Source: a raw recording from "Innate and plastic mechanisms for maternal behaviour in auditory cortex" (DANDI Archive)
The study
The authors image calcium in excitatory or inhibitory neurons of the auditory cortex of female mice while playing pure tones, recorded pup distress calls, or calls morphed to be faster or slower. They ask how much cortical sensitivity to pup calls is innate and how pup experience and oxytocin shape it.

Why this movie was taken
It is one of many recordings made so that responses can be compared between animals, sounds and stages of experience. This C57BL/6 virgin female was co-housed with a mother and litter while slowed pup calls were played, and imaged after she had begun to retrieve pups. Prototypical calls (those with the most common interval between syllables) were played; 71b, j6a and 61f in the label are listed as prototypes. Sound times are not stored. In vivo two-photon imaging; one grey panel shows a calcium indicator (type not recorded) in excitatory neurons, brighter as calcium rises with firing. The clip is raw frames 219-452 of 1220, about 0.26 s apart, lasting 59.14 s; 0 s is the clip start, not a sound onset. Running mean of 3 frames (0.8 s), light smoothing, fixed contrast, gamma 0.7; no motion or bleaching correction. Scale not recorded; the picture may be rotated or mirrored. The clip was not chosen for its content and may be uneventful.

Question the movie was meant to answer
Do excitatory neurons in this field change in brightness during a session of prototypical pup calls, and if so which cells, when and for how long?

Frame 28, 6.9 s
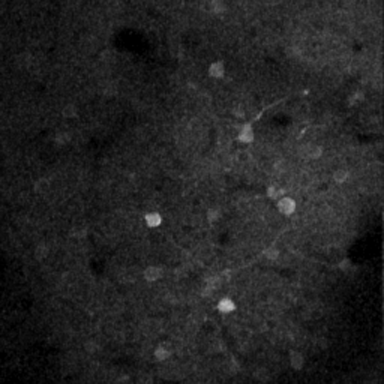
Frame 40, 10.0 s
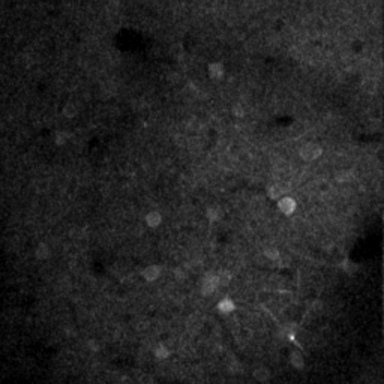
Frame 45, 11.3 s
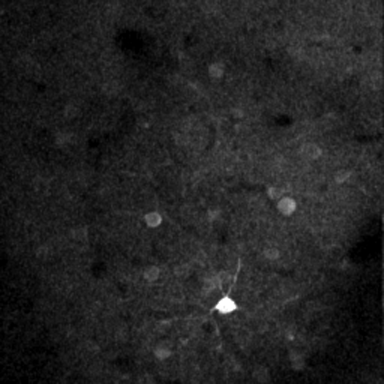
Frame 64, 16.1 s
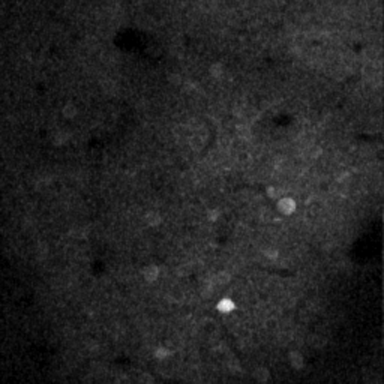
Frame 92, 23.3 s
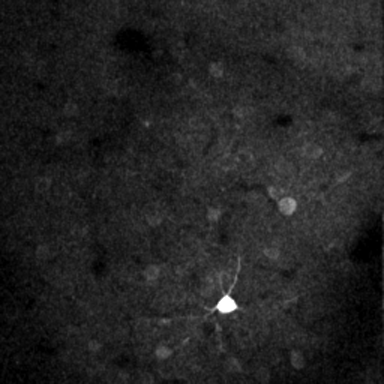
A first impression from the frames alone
A local group re-fires on multiples of about 10 s, with its members joining in different proportions. Frames: the vessel-gap cell's bursts start near 5.9, 16.1, 36.4 and 46.6 s, so the gaps are close to 10, 20 and 10 s. The one skipped slot, near 26 s, falls inside the depth shift that dims this cell's plane, so a burst could have been missed there. Neuropil brightens with at least three of the bursts. The vessel-gap soma is strong near 6 and 37 s, while the rimmed soma is strongest near 47 s, so the group does not repeat as one fixed pattern. Inference: this could be a repeated sound with trial-to-trial variation in which cells respond, or a slow spontaneous population rhythm. A slot near 57 s shows no vessel-gap burst, which weakens strict periodicity. Four events are few.

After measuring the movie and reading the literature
A few brain cells follow a ten-second beat
One auditory cortex cell fired four bursts on a beat of about 10.2 seconds, with up to three neighbours joining in, and cells at two of the same places fired on the same beat in an earlier recording of that mouse, which suggests but does not prove that unlogged sounds were driving them.

The decisive test, alignment to sound times, cannot be run because none were stored. What follows is indirect.

One neuron beside a small vessel gap fires four bursts, all four on a grid of about 40 frames (10.2 s), filling four of the clip's six slots. Of eight cells or spots with enough events to test, it is the only one on a grid; after correcting for eight, chance is about 1.3%. Three neighbours join incompletely: a field-edge cell, a rimmed soma that also fires once off the grid, and a small cell seen once. The rest of the field is largely unrelated. The first reader's observation therefore holds, for a group of four rather than for the top and left cells. The silent slot near 26 s is probably real, since landmarks dimmed by no more than about 30% during the shift.

A sound schedule started with each recording should return at the same phase elsewhere. In the baseline movie of the same mouse, cells at the vessel-gap and field-edge positions rise at two of six slots and at no other time, close to the phase predicted from the main movie; two random events would do so in 1% of cases. The second event is cut by the clip end, and identity rests on position. Across all active sites, movie 192 from another mouse favours the predicted phase (28 of 141 onsets, 14.1 expected, p=0.025) and the tone movie does not (13 of 126, 12.6 expected). Against this, a second movie of the same mouse shows nothing (3 of 63, 6.3 expected), movie 139 is inconclusive, the baseline excess comes mainly from one slot, and a period scan does not single out 40 frames. The four held-out call movies together reach only about p=0.05.

I therefore favour sound-evoked responses on a fixed schedule at 75%, not certainty. Recording length fits 30 trials of 40 frames and the label names three calls, so the silent slots may be one call that this group ignores; that is inference from two cycles.

Neuropil around the group rises 10.9 and 13.5% at one slot type and 4.4 and 4.6% at the other while somata vary far more. Control tissue also brightens, so this is only a hint.

Averaging over three frames blurs onset times but cannot create a 40-frame beat. The excerpt matters more: with 232 of 1220 frames, six slots are seen where about 30 may exist.

The source paper could not be opened. The nearest work opened, PMC4697675, already describes local populations responding together to brief sounds. What remains is one instance and a possible route to recovering lost sound times.

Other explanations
1. Chance regularity in sparse events picked for looking regular: 13%. For: 1 of 8 testable cells is on a grid, site-level p only 0.05 in main and 118, 128 negative. Against: about 1.3% after correction, plus the baseline pair (p=0.010) and movie 192.
2. Slow spontaneous rhythm: 9%. For: most cells fire off the grid, and brightening is partly field-wide. Against: sub-frame-scale regularity across a skipped slot, and a phase shared with another recording.
3. Motion, focus, laser or processing artefact: 1%. Shifts at the four bursts are at most about 0.5 px. The 3-frame running mean blurs onsets and shares them over neighbouring frames but cannot make a 40-frame beat.
4. A non-call event tied to the trial clock, such as equipment noise or movement: 2%. Not testable here.
Within the sound account, random call order is as likely as a fixed cycle.

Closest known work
Nearest opened: PMC4697675 (whole abstract read). Same: local auditory cortex populations respond together to brief complex sounds. Differs: it reports a model motivated by a few discrete states; here, membership varies between slots. Left as new: only this instance, and a possible way to recover lost sound times.
- PMC7677212, source paper: not openable.
- PMC2214813: abstract in search results only. Sparse responses to sounds in unanesthetized auditory cortex, by cell-attached recording.
- PMC8387235 (opened at passages): call responses rise with co-housing, by single units and photometry.
- PMC13431271 (opened at passages): photometry during retrieval; no single-cell playback trials in the passages read.
- PMC13321355 (opened at passages): brain-wide call responses; no two-photon trial data in the passages read.
- PMC11538960 (opened at passages): two-photon ultrasonic call imaging in pups; variability described is between animals.

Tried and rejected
- First ROI coordinates were misplaced by the montage header (a check bottom panel); redone in a check.
- Phase clustering of all onsets in main: 0.32 at 40 frames, tied with 12.5 frames.
- Bulk neuropil phase: no single movie significant (main p=0.08, 128 p=0.08 at a different phase, 118 p=0.32, 139 p=0.37, 192 p=0.78). Pooled main plus 118 p=0.003 at 40 frames but 30 frames scores higher; five call movies p=0.07; four held-out p=0.39.
- A 39.06-frame (10.0 s) grid: none significant.
- Template match to the first event: 118 has one clear match (842, r=0.41), and the second event is cut by the clip end; 128 has none.
- My earlier "rank 1 of 40" overstated the evidence because adjacent frames are smoothed together; replaced by p=0.010.
- The Fisher value printed in a check (0.016) used wrong inputs; with the p values of the same call it is about 0.05.
- Period scan in 118 and 192: 40 frames not singled out, though the score favours long periods.
- A burst hidden by the 26 s shift: rejected.
- A cell tuned to the silent slots: none convincing.

